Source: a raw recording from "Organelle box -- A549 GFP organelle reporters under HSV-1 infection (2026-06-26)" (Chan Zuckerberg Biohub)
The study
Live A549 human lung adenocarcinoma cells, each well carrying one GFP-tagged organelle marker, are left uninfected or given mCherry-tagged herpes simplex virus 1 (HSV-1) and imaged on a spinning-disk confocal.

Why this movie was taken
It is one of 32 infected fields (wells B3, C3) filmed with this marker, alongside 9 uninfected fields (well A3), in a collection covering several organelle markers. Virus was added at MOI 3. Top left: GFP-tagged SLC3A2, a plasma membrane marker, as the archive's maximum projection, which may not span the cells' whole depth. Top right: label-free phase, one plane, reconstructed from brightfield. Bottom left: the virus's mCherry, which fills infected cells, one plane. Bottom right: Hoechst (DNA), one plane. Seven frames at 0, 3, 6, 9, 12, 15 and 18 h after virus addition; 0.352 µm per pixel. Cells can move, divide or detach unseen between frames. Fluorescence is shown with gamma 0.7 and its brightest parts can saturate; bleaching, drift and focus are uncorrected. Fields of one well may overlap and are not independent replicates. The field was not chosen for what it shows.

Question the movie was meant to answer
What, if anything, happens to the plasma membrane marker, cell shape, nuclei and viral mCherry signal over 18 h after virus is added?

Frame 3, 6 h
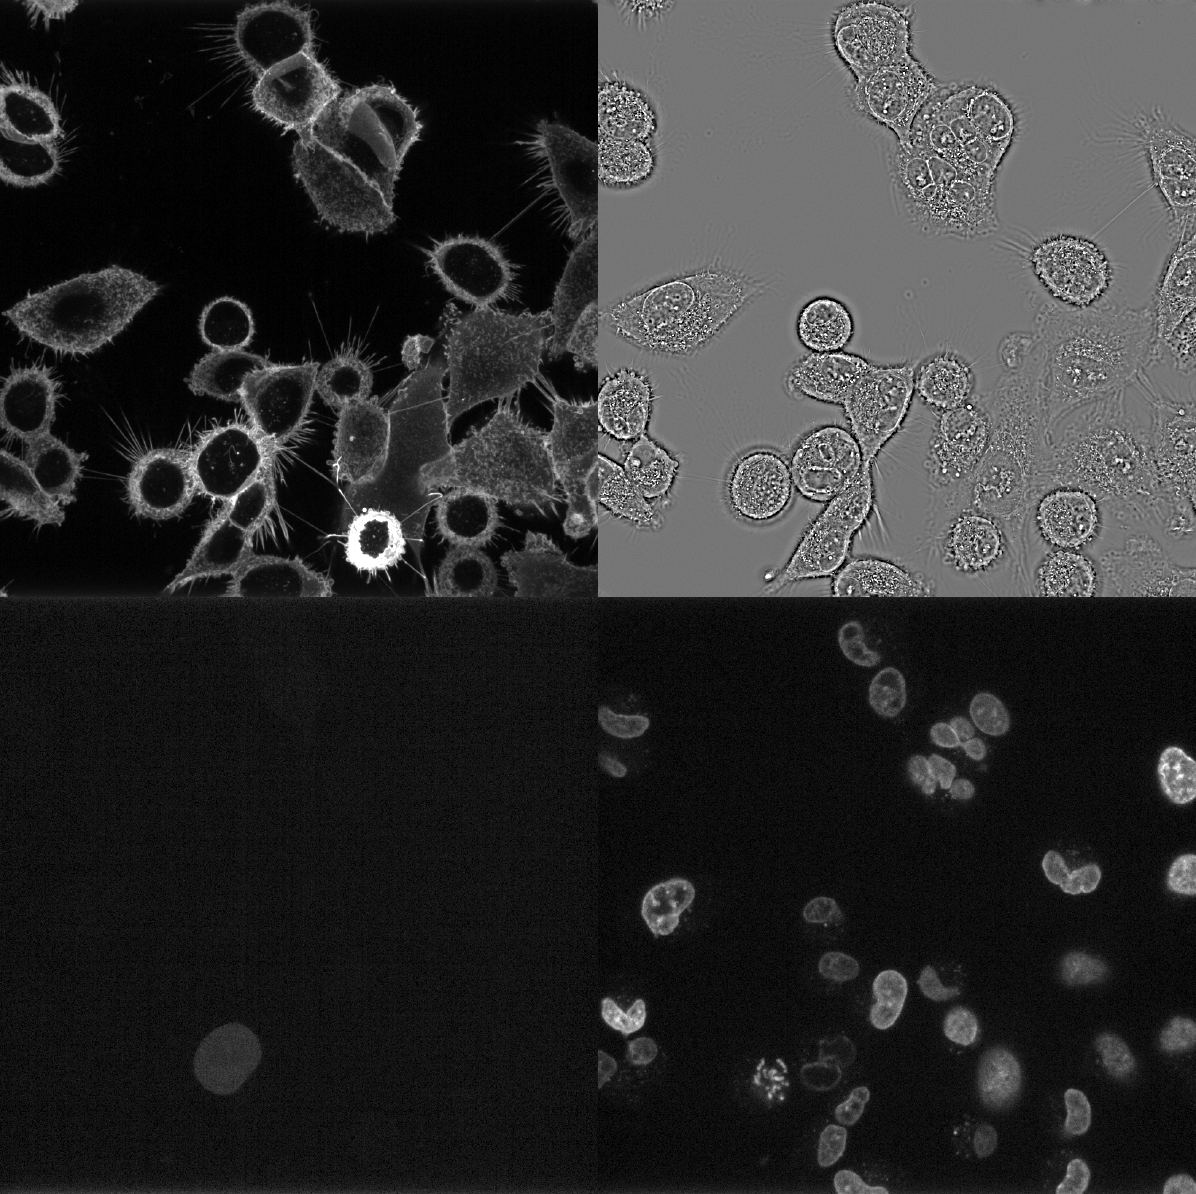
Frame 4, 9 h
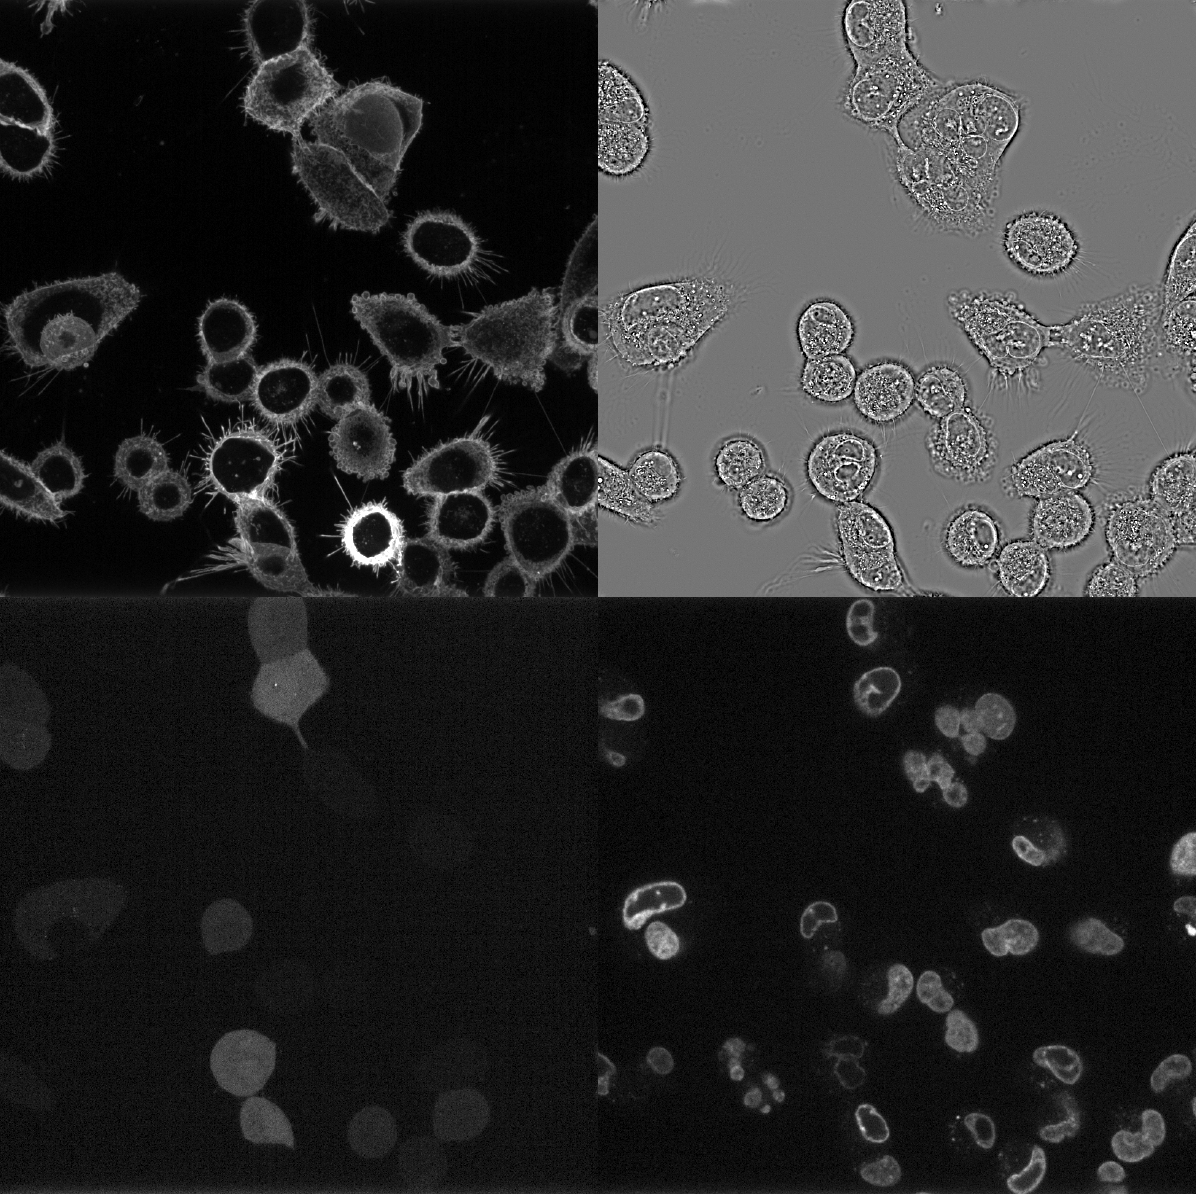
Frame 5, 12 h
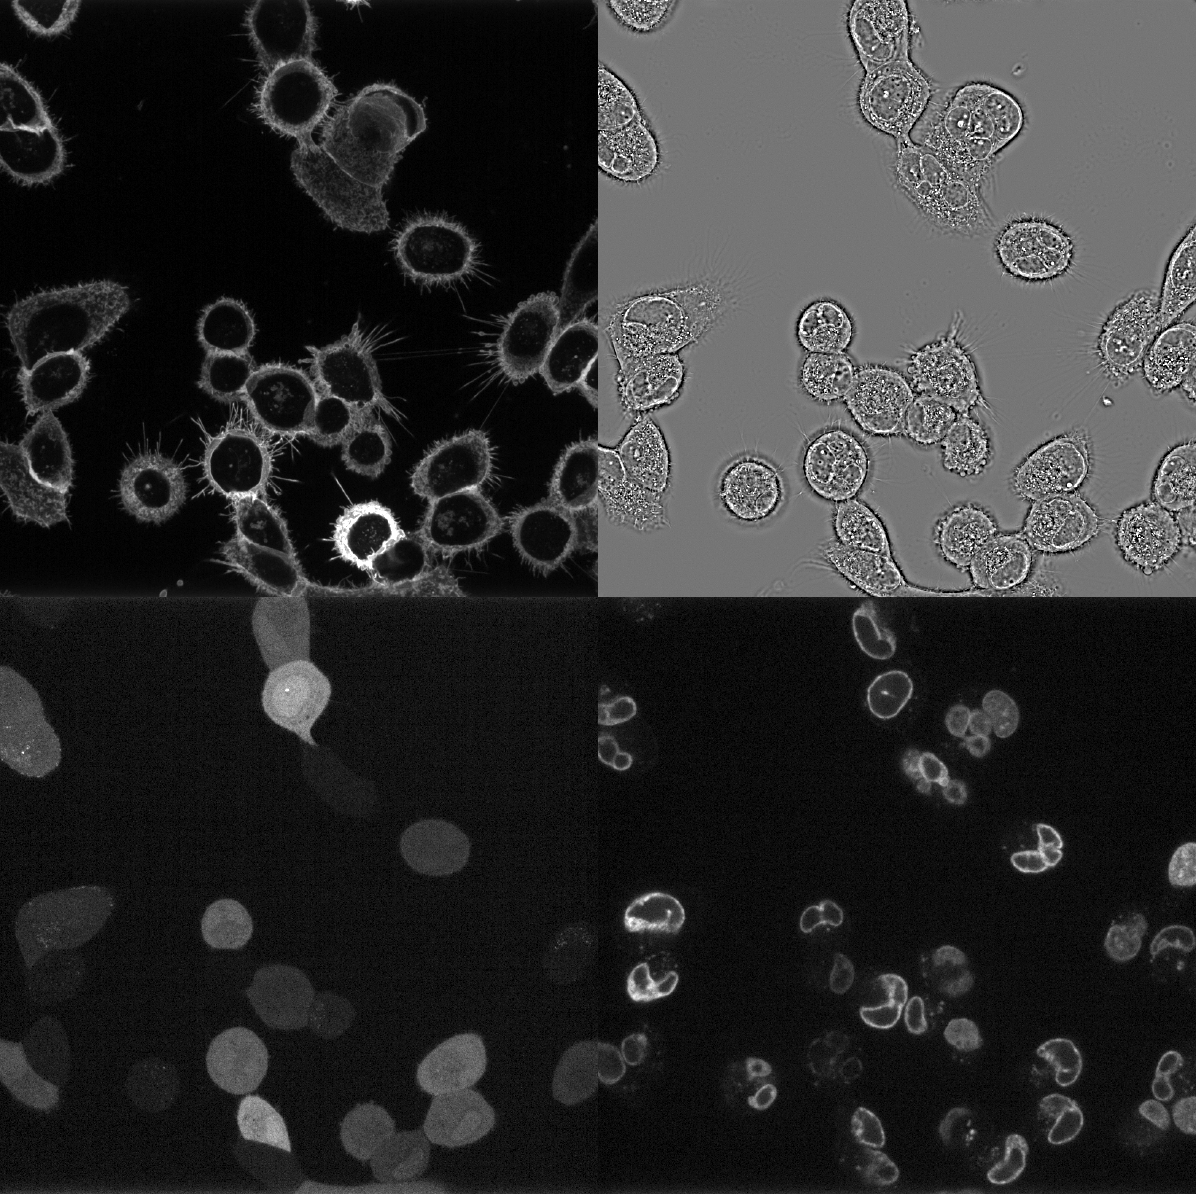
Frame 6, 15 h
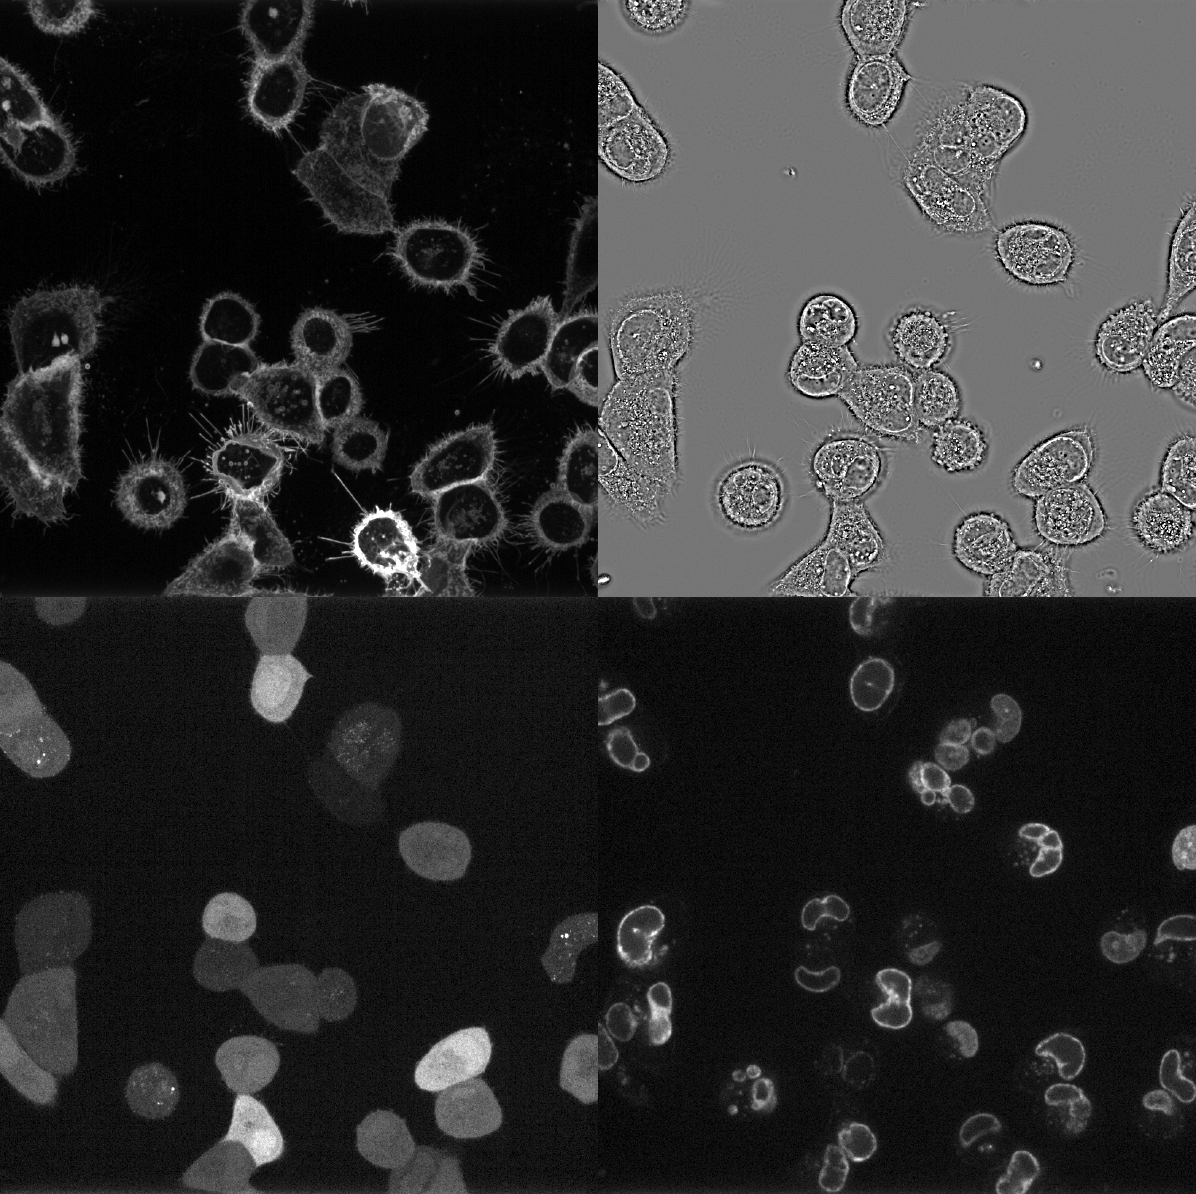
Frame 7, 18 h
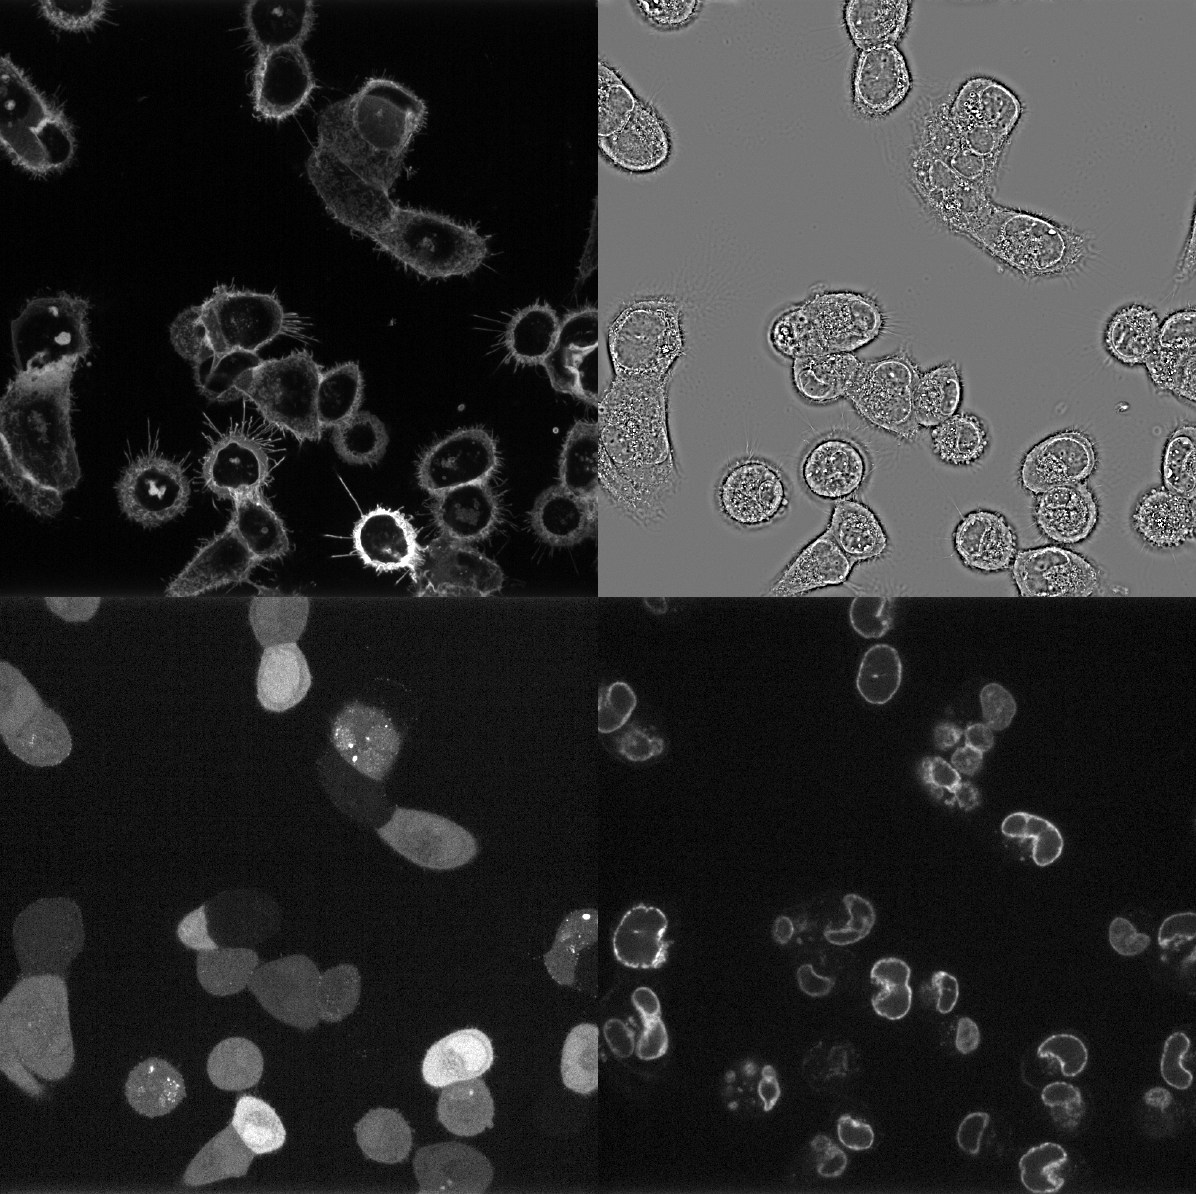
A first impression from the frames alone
SLC3A2 gathers into compact internal bodies as the surface label fades. Seen: scattered internal SLC3A2 signal at 12 h becomes a few large, bright bodies by 15-18 h in some infected cells, while surface outlines dim. The notes offer endocytosis or disturbed trafficking. Established, from memory and to be verified: CD98 heavy chain has been reported to redistribute toward the nuclear membrane in HSV-1-infected cells and to take part in nuclear egress. Inference: the marker may itself be a virus-engaged host protein, not a passive membrane label. The bodies here are compact and not an even nuclear rim, so they could be a different stage, a stalled secretory or endosomal compartment, or aggregated GFP fusion. One cell already had internal label at 0 h, so internal SLC3A2 alone is not specific to infection.

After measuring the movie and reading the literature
Surface protein gathers inside a few herpes-infected cells
Late in herpes simplex infection, a tagged surface protein (SLC3A2) builds up in large bright bodies beside the nucleus in two followed cells, but such bodies are rare (7 of 198 interior views in four infected fields) and the uninfected cells could not properly be compared.

What decides this was not testable here: the compartment, the source of the protein and whether infection causes the change. No marker or z-stack was available, and the uninfected comparison lacked power.

SLC3A2, or CD98 heavy chain, is normally at the cell surface. Two HSV-1-infected cells in this field were followed and both build up the GFP-tagged protein inside their outlines. In the isolated rounded cell one object grows from 4.0 to 7.9 to 22.8 um2 between 12 and 18 h, reaching about 15% of the cell's signal, unsaturated. In the left-hand cell bodies appear at 15 h and cover 22.7 and 9.5 um2 at 18 h, larger but no brighter. Both cells carry mCherry; in projection the bodies sit at the edge or indentation of the nucleus, without an even rim.

Such bodies are rare. In four infected fields, 7 of 198 open-interior cell-frames at 12-18 h had one of at least 8 um2, against 0 of 192 at 3-9 h; C3_1 had none, and B3_5 and B3_10 had none left at 18 h. The count misses some: only one cell was scored at 18 h in the main field, where two are known. Uninfected fields gave 0 of 15, but about 0.5 would be expected at the infected rate, and pasted-in bodies were found in only 5 of 28 control tests. Bright bodies also occur at 0-3 h, before mCherry.

Surface fading is slight: 18% in the isolated cell, after a small rise. Outlines fall 12-18 h in all four infected fields, but also in one of two controls. The striking dimming of the field mostly follows loss of covered area as cells round. Transfer from surface to interior is not shown.

Projection matters. It can lay a fold or neighbour over a cell, and rounded cells open a dark interior that flat cells hide. That may create much of the apparent infected-uninfected difference in faint puncta, which I did not count. It does not easily explain growth in an already open, isolated cell. That cell follows two joined cells at 9 h, so membrane taken in by failed division is possible.

Gathering in a juxtanuclear Golgi or endosomal compartment is my leading inference, about 45%. It resembles reported HSV-1 organelle remodelling (PMC7948757), although that ends in fragmentation. Storage or aggregation is the main rival. The nearest paper on this protein, PMC8146395, places CD98hc at the nuclear membrane; the pattern here differs. The archive's 3D stacks are the next test.

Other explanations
1. Lysosomal/autophagic storage or aggregated GFP fusion in stressed cells, about 25%. For: isolated cell passes through an abnormal mitosis; pre-mCherry bodies. Against: the left cell has a single large nucleus. No marker tests it.
2. Surface membrane taken in by failed division, cell engulfment, or folds and debris overlaid by projection, about 15%. For: at the isolated cell's site there are two joined cells at 9 h and one multi-micronucleated cell at 12 h, so daughters may have re-merged or one was lost, and identity across that gap is inferred; the left cell lies against, and at 9 h overlaps, another cell. Against: isolated cell's body has a dark moat (median 0.66 at the centre, 0.016 at 12-16 px, 0.18 at the edge) and grows after 12 h.
3. Nuclear-envelope recruitment of CD98hc, about 5%. For: described in a review. Against: compact, no rim; a deep invagination is not excluded.
4. Unresolved other, about 10%.
Separate and not exclusive: visibility. Rounded cells, taller than the projected slab, expose an interior that labelled surface hides in flat cells. Likely explains much of the apparent infected/uninfected difference in faint puncta. Infected fields give 10-24 open interiors per frame from 6 h, controls 0-5. It does not explain growth in the isolated cell, already open at 12 h. Saturation and bleaching are not supported.

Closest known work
PMC8146395 (opened, passages), nearest: review stating that CD98hc, with p32 and beta1 integrin, is recruited to the nuclear membrane in HSV-1-infected cells; knockdown accumulates enveloped virions in inner-nuclear-membrane invaginations; without UL34 it is dispersed. Same: same protein, same virus, internal location. Differs: nuclear membrane, not compact bodies. The primary study was not found in the search.
PMC7948757 (opened, passages): infected fibroblasts; Golgi compacts and early endosomes gather beside the nucleus, then fragment as cells round. Same: juxtanuclear gathering, rounding, protrusions, indented nuclei. Differs: SLC3A2 not in the passages read; latest stage fragments.
PMC11265375 (opened, passages): viral gE retrieved from plasma membrane to the assembly compartment in neuronal cells. Differs: viral protein and cell type.
PMC7539533 (opened, passages): surface proteome at 6 h; the passages returned did not discuss SLC3A2 or CD98; tables not seen.
PMC8706699 (opened; no CD98 match).
Left as new: only large compact juxtanuclear SLC3A2 bodies in a small minority of infected cells, compartment unknown.

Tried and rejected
A check gave no output. The general bright-spot detector mostly marked surface folds, microvilli and debris, including in controls; its output was cut off before the spike-in results. The looser mask included gaps between cells; its hits are reported where they oppose the reading. Strict enclosed interiors with spike-ins recovered 204 of 351 in infected fields and 5 of 28 in controls. The isolated-cell figures in a check showed body share 0.110, 0.146, 0.069 (not rising), but the segment was 4500-7516 um2, so it had merged neighbouring cells; replaced by a circular mask in a check. Saturation and field-wide bleaching not supported. mCherry coincidence: no excess at 18 h, though slightly higher in the body at 12 and 15 h (0.050 vs 0.044; 0.190 vs 0.160).

